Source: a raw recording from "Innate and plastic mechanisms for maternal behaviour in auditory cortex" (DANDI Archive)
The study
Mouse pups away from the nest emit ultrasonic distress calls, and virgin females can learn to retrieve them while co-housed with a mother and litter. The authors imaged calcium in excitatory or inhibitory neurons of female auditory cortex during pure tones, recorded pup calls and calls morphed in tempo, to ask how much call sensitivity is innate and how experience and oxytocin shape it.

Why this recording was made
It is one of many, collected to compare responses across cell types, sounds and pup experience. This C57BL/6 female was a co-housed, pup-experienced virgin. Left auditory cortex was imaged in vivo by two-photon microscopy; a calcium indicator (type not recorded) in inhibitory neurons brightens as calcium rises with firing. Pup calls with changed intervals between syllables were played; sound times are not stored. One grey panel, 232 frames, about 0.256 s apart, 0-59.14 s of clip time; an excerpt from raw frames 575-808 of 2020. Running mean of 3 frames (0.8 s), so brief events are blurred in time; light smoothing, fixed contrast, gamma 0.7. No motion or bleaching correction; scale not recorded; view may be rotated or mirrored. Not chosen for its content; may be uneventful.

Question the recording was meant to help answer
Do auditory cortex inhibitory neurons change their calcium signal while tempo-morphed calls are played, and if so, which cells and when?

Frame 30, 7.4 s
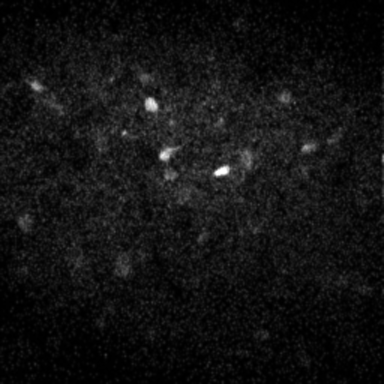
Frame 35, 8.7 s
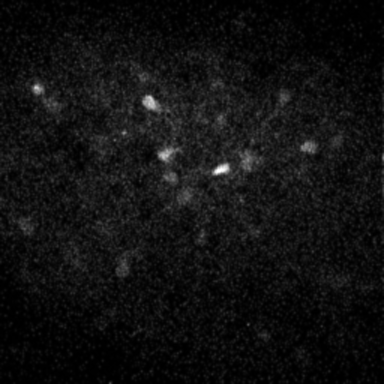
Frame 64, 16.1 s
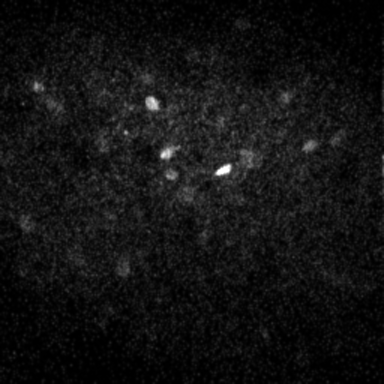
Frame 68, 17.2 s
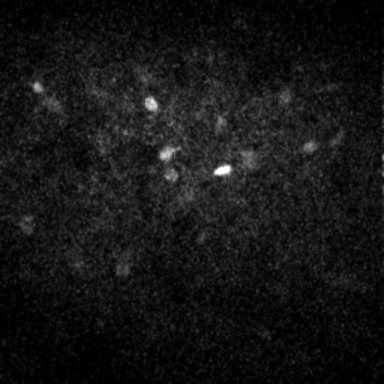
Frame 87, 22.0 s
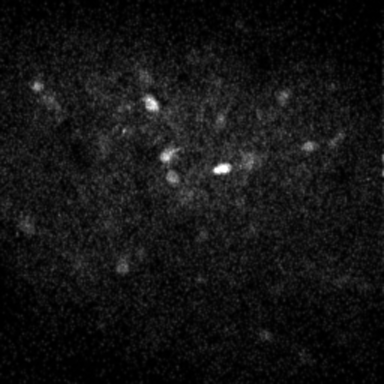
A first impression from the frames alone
Shared neuropil swells recur about every 10 s. Seen: the notes place neuropil peaks near 7, 18-20, 28, 37.5, 48.4 and 57.6-58.1 s, about 9-12 s apart, with sizes from under a tenth to about two-thirds. The notes treat each event separately and do not remark on the spacing. Inference: repeated sound trials could pace interneuron recruitment, with amplitude varying by call tempo or brain state. A spontaneous infraslow network rhythm could also do this. Known elsewhere: vessel calibre can oscillate near 0.1 Hz, and blood absorption or tissue displacement could then modulate fluorescence. Six peaks chosen by eye, some of them weak, may look regular by chance.

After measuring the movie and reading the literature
Ten-second glow swells probably follow the sound schedule
The background glow between inhibitory cells in this mouse's hearing cortex rises about every ten seconds, and across six recordings 27 of 33 presumed sound trials begin with such a rise, so the spacing probably reflects the sound schedule, although the sound times are not stored.

A sound cause cannot be shown here: sound times are not stored, no silent movie exists in the set, and only excerpts of each recording are available.

What is seen: labelled neuropil swells repeatedly. Peaks occur at 6.9, 19.7, 27.9, 37.6, 48.4 and 58.1 s. All six listed swells are present, but two comparable ones, at 45.8 and 55.8 s, were omitted. They exceed noise and are shared between quadrants (slope correlation 0.67-0.81). Image motion explains 9% of the trace, and cell bodies brighten unequally at the largest swell, which argues against a gain change.

This clip alone shows no rhythm. Autocorrelation near 10 s is negative, the main period is about 20 s, and 0.1 Hz power matches red noise (p=0.20). Folding it alone at 40 frames gives p=0.29.

Pooling movies supports pacing. Recording lengths of 2020, 1220 and 820 frames suggest a 20-frame lead and 40-frame trials, 10.24 s; the session name lists five durations (inference). The six clips, from four mice, start at different raw frames. On that grid, 27 of 33 grid lines are followed by a neuropil rise (shift null mean 14.9, none of 2000 as high): 5/6 in main, and 6/6, 5/5, 4/5, 4/5 and 3/6 in the others. Forty is the best block length dividing the recordings (p=0.003), and alignment remains without any one movie (p=0.0015-0.044). Corrected for scanning periods, p is 0.012-0.068. Red noise with the same running averages did not reproduce it, so averaging and excerpting are unlikely sources. A spontaneous rhythm or vasomotion has no reason to align across animals to frame count.

Against this: the same mouse's rec_15980485 does not match (3/6); subsets by mouse are not significant alone; the 37.6 s swell begins before its grid line; rec_15980577 is 79% predictable from motion; period 57.5 wins under one filter; and somata follow weakly, 93 of 148. Small vertical shifts also lock (p=0.005), so sound-triggered movement or arousal may contribute, as reported in visual cortex (PMC9905016). Locking survives motion regression (p=0.024).

I conclude, at about 0.7, that the spacing reflects the trial schedule, with irregular state-like swells added. The claim covers these six interneuron recordings only. Pup-call-evoked calcium in this cortex is known (PMC8387235), and call-evoked inhibitory responses are the source study's subject. The finding is ordinary; its practical use is that the grid may recover missing sound times.

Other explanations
(a) Sound-triggered movement or arousal rather than direct auditory drive (0.25 as main cause of the lock; it shares the trial grid, so it overlaps the best explanation). For: vertical image shift locks to the grid, p=0.005, and the dark edge p=0.03; sounds evoke stereotyped movements elsewhere (PMC9905016). Against: movement magnitude (p=0.27), horizontal shift (0.63) and frame correlation (0.83) do not lock; neuropil lock survives motion regression, p=0.024.
(b) Chance regularity from peaks picked in red noise (0.12). For: single-clip p=0.20-0.29 and two omitted peaks. Against: 27 of 33 rises.
(c) Spontaneous infraslow rhythm (0.1). For: large irregular swells. Against: no 0.1 Hz excess; alignment across four mice.
(d) Focus or motion artefact (0.05). R2 with motion 0.09 in main, but 0.30 in rec_15980482 and 0.79 in rec_15980577; alignment without rec_15980577 p=0.0025, without rec_15980482 p=0.044.
(e) Vasomotion or blood absorption (0.03). Not tested: no vessel or inert channel. Should not align across mice unless evoked.
(f) An acquisition event every 40 frames, such as a gain or light change (0.03). Against: soma ratios vary 1.14-1.78 and the dark edge rises less, and trial rises vary from -8.5 to 27%. Not excluded outright.

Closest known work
Nearest opened: PMC8387235 (selected passages). Same: pup-call-evoked calcium in left auditory cortex of co-housed virgins, by GCaMP6s bulk photometry, a signal comparable with shared neuropil. Differs: no interneuron label in the passage, photometry, no trial-spacing statement.
PMC9905016 (selected passages): broad sound-evoked activity predicted by stereotyped movement. Differs: visual cortex, spikes.
PMC7677212 (source; tried, not readable): the same recordings; whether neuropil was analysed is unknown.
Openings only, not opened: PMC11538960, two-photon responses to ultrasonic calls in young auditory cortex; PMC10499203, sound plus locomotion coding; PMC11023696, stimulus-entrained vasomotion.
Left as new: only the inferred 40-frame schedule for this archive and that it is visible in interneuron neuropil; no new biology is claimed.

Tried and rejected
- In-clip 0.1 Hz rhythm by spectrum and autocorrelation: not supported.
- Interval regularity: depends on leaving out two of eight peaks.
- Folding main alone: p=0.29. EV105 alone 0.07-0.10; other three mice alone 0.09-0.19.
- Rayleigh: all movies p=0.052, n=56; main alone 0.027, n=8; each other movie 0.10-0.66.
- Block lengths 20, 25, 50, 100: no alignment.
- Motion as full cause: rejected for main, not for rec_15980577.
- Somata: 93 of 148 weakly positive. No per-cell response claimed.
- First registration script failed, repeated in a check.
- Not possible: full recording, silent control, vessel or inert channel.

